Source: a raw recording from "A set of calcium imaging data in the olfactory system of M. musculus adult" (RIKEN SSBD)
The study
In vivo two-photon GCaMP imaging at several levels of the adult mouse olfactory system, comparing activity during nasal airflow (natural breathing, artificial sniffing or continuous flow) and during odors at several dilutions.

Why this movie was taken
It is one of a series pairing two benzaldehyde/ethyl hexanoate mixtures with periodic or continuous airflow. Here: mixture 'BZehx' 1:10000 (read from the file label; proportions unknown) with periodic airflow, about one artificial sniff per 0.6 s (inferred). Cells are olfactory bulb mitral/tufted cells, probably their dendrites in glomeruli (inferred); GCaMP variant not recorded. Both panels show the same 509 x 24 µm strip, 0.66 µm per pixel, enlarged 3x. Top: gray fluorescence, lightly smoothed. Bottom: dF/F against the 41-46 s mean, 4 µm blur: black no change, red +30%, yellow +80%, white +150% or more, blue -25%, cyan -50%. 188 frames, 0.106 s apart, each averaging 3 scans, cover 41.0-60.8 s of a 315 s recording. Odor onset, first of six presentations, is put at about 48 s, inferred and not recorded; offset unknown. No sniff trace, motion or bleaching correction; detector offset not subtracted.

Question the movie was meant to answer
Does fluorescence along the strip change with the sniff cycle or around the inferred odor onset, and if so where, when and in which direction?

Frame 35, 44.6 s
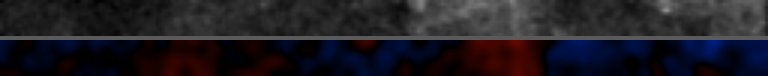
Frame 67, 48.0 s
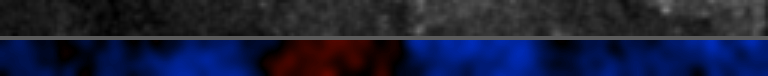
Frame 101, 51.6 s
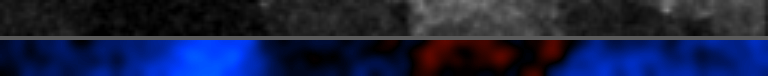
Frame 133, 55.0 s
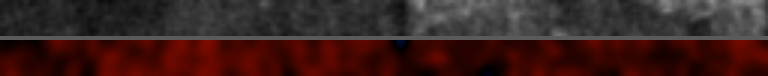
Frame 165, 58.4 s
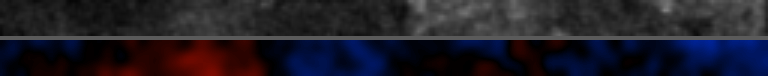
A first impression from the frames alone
After brief odor excitation, the patch's output dendrites drop below pre-odor calcium and nearly lose their sniff rhythm for about 2.5 s, then regain it. Seen: the patch rises to about 75% near 48.8 s, crosses its mean by 49.8 s and sits 20–25% below it until about 52.3 s as an almost unbroken band in the kymograph. Its swing falls from about ±16% to ±2%, while the terminal stretch keeps its own swing and the first bright stretch still bursts. The rhythm returns from about 52.4 s, before the mean level has fully recovered. Known: periglomerular and granule cell inhibition can hold output cells below rest, and other work reports prolonged inhibition of later glomeruli by early ones (PMC12236928). Inferred: airflow drive is blocked here, either at the output dendrites or by adapted or presynaptically inhibited sensory axons. A shared focus shift would not silence one patch alone. The earlier notes report the same loss with the companion mixture and a shallower dip in continuous flow.

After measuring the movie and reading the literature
Sniff rhythm nearly vanishes after brief odor
In two of two recordings with artificial sniffing of one strip of mouse olfactory bulb, a probable glomerulus fell below its resting signal after a brief odor response and followed the next four sniffs at no more than about a fifth of its normal strength, before recovering gradually.

First, what could not be tested. The other five presentations, sensory-axon recordings, a calcium-insensitive reference, single odors and drug block are all absent. The cause is therefore inference, and everything below concerns one patch in one strip.

A glomerulus can follow sniffing in clean air, because airflow itself drives some sensory neurons. Before odor this patch rises and falls with every artificial sniff. Odor lifts it to +0.73 dF/F for about two sniffs. It then drops through its mean at 49.8 s to about -0.23, lower than its usual sniff troughs. In the four cycles starting 50.0-51.8 s its swing is 4-21% of normal, and 4 of 4 lie below the smallest of 12 pre-odor cycles. The companion mixture repeats this, 4 of 4 cycles at 2-17%. Recovery is gradual and in phase, with normal swing held from about 54.2 and 54.8 s. In 2 of 2 continuous-flow movies the patch dips by 0.07-0.10, with no rhythm to lose.

Two measurements narrow the claim. The loss is not confined to the patch: a second odor-excited stretch is below its own normal range in 4 of 4 cycles in both movies, and the far left, dim middle and right end in some cycles of one or both. Those losses are smaller, and only the brightest stretch is never reduced. Also, when swing is divided by remaining brightness, it is almost normal by the third cycle; only the first two collapse clearly. Much of the later loss may therefore be the patch simply being dim, exaggerated by indicator nonlinearity.

Movement, focus, blur and averaging do not produce it. Landmarks beside the patch hold, 15 of 15 sub-blocks agree in each movie, and sampling is 5.6 frames per sniff throughout.

My best account is that airflow-linked excitation of these dendrites fails for about four sniffs, so level and rhythm fall together. Whether sensory neurons adapt, release falls, or output cells are inhibited is open. PMC8059884 found suppressed mitral/tufted calcium nearly always matched by suppressed glutamate, which tilts me slightly to the input side. The inhibition cited by the first reader (PMC12236928) was measured over more than 180 ms, not seconds.

The nearest known work I opened, PMC13066794, already reports inverted post-odor activity in mitral/tufted glomeruli lasting seconds. What remains new is the cycle-by-cycle shrinking and recovery of a clean-air rhythm. The likely source paper could not be opened and may show it. I rate this a clean, repeated example of a known kind of post-odor suppression.

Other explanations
1. Inhibition of output dendrites with input intact, about 0.25. For: the dip begins within 0.3 s of the end of the patch's odor response; other stretches also lose some swing. Against: the glutamate result of PMC8059884; suppression measured in PMC12236928 lasted more than 180 ms rather than seconds, in a different paradigm.
2. Indicator floor or nonlinearity, about 0.15 as main cause of the lost swing, and likely a contributor. For: swing relative to remaining brightness is 0.43 and 0.37 in the third cycle, at or just below normal; the patch becomes as dim as its surround. Against: relative swing is 0.05-0.20 in the first two cycles; a low level itself needs reduced drive.
3. Intrinsic after-suppression of strongly fired cells, about 0.1. Against: the stronger response of the brightest stretch is not followed by loss. In continuous flow a larger patch response precedes a shallower dip, though baselines differ.
4. Lingering mixture component blocking this receptor: part of the input-side account, about 0.15. Single odors were not available.
5. Weaker sniffs or a general change of state: cannot explain a loss to 2-21%, since the brightest stretch is enhanced, but may contribute to the modest drops seen elsewhere. Below 0.05 for the patch.
6. Focus or movement: below 0.03.

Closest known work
Nearest: PMC13066794 (passages read): mitral/tufted glomerular dendrites in awake mice; post-odor activity is an inverted version of the odor response and lasts seconds. Same: post-odor inversion at output dendrites. What is left as new: a cycle-by-cycle measurement of a clean-air artificial-sniff rhythm shrinking and recovering, in one patch. I did not see this in the passages read.
PMC8059884 (passages read): glutamate onto mitral/tufted dendrites; biphasic excited-and-suppressed responses in 3.5% (26/748) of pairs; inhalation coherence falls with concentration; suppressed calcium matched by suppressed glutamate. Differs: mostly during odor.
PMC6597857 (passages read): artificial inhalation at 0.25 Hz; suppression rare and its detection dependent on baseline activity.
PMC12236928 (passages read): later glomeruli's output suppressed by earlier ones, over 180 ms; here the patch is itself excited first.
PMC7335155 (passages read): antagonism by mixtures in sensory neurons; supports the receptor-level rival only.
PMC3610170 (passages read): odor signals need sniff control; here sniffing is artificial.

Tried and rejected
- Movement or focus: stable landmarks and contrast. Registration during the odor itself fails because brightness patterns change, so it was not used.
- Spatial averaging or blur: 15 of 15 sub-blocks show the loss in both movies. The 4 um blur is small against a patch of about 56 um. Three-scan averaging leaves 5.6 frames per sniff, enough for this rhythm, and is the same before and after odor. The color palette was decoded, and minima (-0.30, -0.36) are not clipped. The unsubtracted offset understates depth equally across time and cannot create the loss. Excerpting to the first presentation cannot create the loss but prevents a test of reliability.
- Strict restriction to one patch: rejected by the per-cycle counts.
- Rhythm loss fully independent of dimming: not supported.
- Subtracting the far-left signal from the patch: uninformative, because the two have different phases.
- Absolute floor across movies: dropped, because contrast scaling differs per movie.
- Amplitude overshoot after recovery: 0.193 against 0.155 in main, 0.203 against 0.188 in movie 24; not pursued.

